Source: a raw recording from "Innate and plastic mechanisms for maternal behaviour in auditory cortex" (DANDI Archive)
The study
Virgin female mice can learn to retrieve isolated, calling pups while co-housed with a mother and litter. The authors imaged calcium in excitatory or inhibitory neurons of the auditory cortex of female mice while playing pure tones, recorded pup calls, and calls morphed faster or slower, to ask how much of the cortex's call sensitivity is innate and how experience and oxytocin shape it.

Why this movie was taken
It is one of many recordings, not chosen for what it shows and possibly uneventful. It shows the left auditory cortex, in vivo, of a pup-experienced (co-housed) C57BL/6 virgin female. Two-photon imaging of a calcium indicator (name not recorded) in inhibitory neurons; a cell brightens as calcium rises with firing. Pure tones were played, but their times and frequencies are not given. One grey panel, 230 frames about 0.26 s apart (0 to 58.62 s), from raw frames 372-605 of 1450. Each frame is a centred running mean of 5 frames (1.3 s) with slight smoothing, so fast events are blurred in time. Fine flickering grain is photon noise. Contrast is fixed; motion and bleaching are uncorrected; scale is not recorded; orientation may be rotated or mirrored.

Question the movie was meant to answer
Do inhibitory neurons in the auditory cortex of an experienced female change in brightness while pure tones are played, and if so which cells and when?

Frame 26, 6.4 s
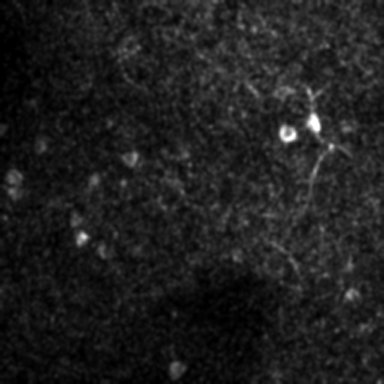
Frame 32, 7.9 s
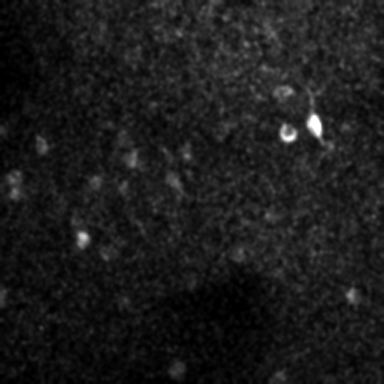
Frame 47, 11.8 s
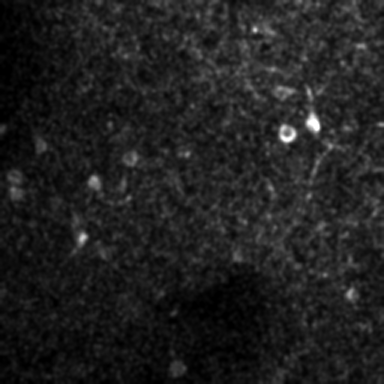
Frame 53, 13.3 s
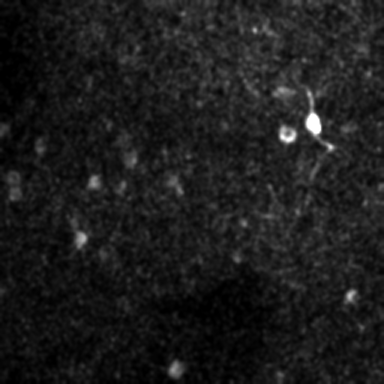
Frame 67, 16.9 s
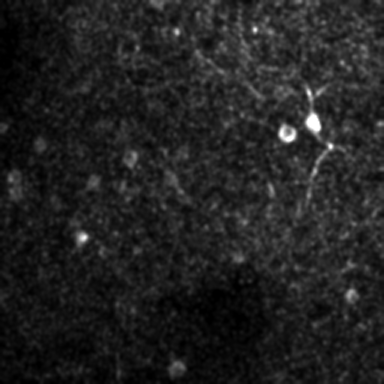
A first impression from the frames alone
One interneuron holds a calcium plateau for about 15 s, then returns to baseline. Seen: the soma is dim at 0-1.5 s, several times brighter from about 4 to 18 s, a grey wedge by 21.8-23.3 s, and never regains that level. A dim state with a similar tissue view recurs at 36-41 s, when the same thin hooked neurite far from the cluster is back in view as at 1.5 s. Depth therefore does not explain the whole episode. Known: calcium from brief spiking normally clears in about a second, so this needs sustained firing or slow clearance. Inference: possible causes are a state-driven bout (arousal, neuromodulation, movement), an intrinsic plateau, or unusual calcium handling. A single short tone would not be expected to do this alone. Dendrites at both ends look about equally bright at 6.4, 12.5 and 16.9 s, so the elevation probably covers the whole cell.

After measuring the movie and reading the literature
One interneuron's 16-second bout of raised calcium
One inhibitory nerve cell in a mouse's hearing cortex kept raised calcium for about 16 seconds with at least three stronger surges on top, its flat look is partly a display limit, and the same cell did this more briefly in one other recording.

What drives this event cannot be tested: tone, pupil and running times are not deposited, and only frames averaged over 1.3 s were available. What can be tested is whether one bipolar-looking inhibitory neuron held raised calcium for about 15 s. It did, for about 16.

The soma is above 1300 units almost continuously from 4.1 to 21.0 s, against 550-590 at the start. All 12 episode blocks of 1.3 s exceed all 27 later blocks. It is the longest above-half run among 201 ROIs in six movies. Frames matched on neighbouring cells still show a two- to threefold rise, so focus does not explain the episode. Focus does contribute: brief tissue excursions lift the soma signal outside the bout as much as inside, and the later peak near 26 s is probably one. Prediction from distant tissue failed, so the depth argument rests on local matches.

The smooth plateau is partly a display product. On average 58% of the soma core is at the ceiling. Unclipped dendrites surge three times, at 6.7, 12.5 and 17.4 s, to 528-708 against a later maximum of 236, and nearly return to baseline between. An independent soma annulus shows three peaks, two of them at the same times. I first counted six pulses from a mask drawn on the episode itself; that count is not secure. Yet the soma floor is real: in 14 little-clipped episode frames the core stays at 1463 or more, and 0 of 61 frames fall below the later 95th percentile. Averaging could fill gaps between close bursts, so continuous firing and rapid repeated bursts are not separated. Falls by half within about 0.5-1 s argue against slow clearance. 'The elevation covers the whole cell' holds at the surges the reader chose, not equally between them.

The same cell is visible in one other movie, during pup calls, and bouts twice there, one of them for 6.4 s. The behaviour is therefore not confined to the tone recording. This is one cell in one mouse; long runs in two cells of other mice lack depth control.

A state-driven firing bout is the leading inference, with repeated tone responses next. Auditory-cortex VIP signals with sustained and arousal-linked components are known (PMC9683790), though this cell's type is unknown. The source paper could not be opened. Two neighbours dim during the bouts in both movies, but they covary with each other and with depth excursions, so this is a weak lead.

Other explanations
1. Depth shift alone: about 0.07. Against: matched frames, dendrites, and the second movie. For: two neighbours are dim throughout, excursions move the soma signal (r target-ring -0.57 in, -0.77 out), the 26 s peak is probably depth, and in the pup-call bout the ring is also lower (843 versus 952).
2. Summed responses to successive tones: about 0.3 as driver, a version of the firing bout. For: surges about 5 s apart. Against: they cease by 21 s, involve few cells, and the cell also bouts under pup calls. Cannot be tested without sound times. The reader's refuting test, separate responses to each tone, is therefore not met or excluded.
3. Intrinsic plateau or barrage firing: about 0.1. For: published duration fits and the soma floor stays raised. Against: dendrites nearly return to baseline between surges.
4. Slow clearance or unhealthy cell: about 0.03. Against: fast falls, return to baseline, repeats.
5. Display and averaging: the ceiling produces the flat soma top. The 1.3 s running mean can fill troughs, so closely spaced bursts could look like a continuous floor. Neither can produce the 16 s elevation.

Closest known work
Nearest opened: PMC9683790 (passages). Same: VIP interneuron calcium in auditory cortex followed with pupil and running over 60 s; a 'sustained' response class and arousal modulation. Differs: identified cells, reward task, auditory-cortex signal by photometry. What is left as new is only one unidentified cell's bout, in two recordings of one pup-experienced mouse.
PMC10216262 (passages): same area, SOM and non-SOM cells modulated by running and pupil; differs in known identity and behaviour.
PMC3952511 (passages): barrage firing of neocortical neurogliaform cells in vivo, 35.7 +/- 10.9 s; differs in being evoked by current injection, under anaesthesia, in another area and cell type.
PMC4460767 (passages): bipolar VIP cells in A1, spontaneous rate 0.85 Hz, anaesthetised; no long bouts in the passages read.
PMC8058405 (abstract only): running effects in auditory cortex not mediated by VIP cells. PMC7318612 (abstract only): axial motion artefacts.

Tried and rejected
My earlier reading of six discrete pulses with no plateau is withdrawn: the rim mask came from episode data, and an independent annulus found three peaks while weakly clipped soma frames kept a raised floor. Ridge prediction from tissue components failed (R2 -0.58). Whole-field matching is weak (r=0.15). Population periodicity gave no period shared by the movies. Footprint area is inflated by clipping. No global brightness decline that bleaching would give: field median 216-249 throughout.

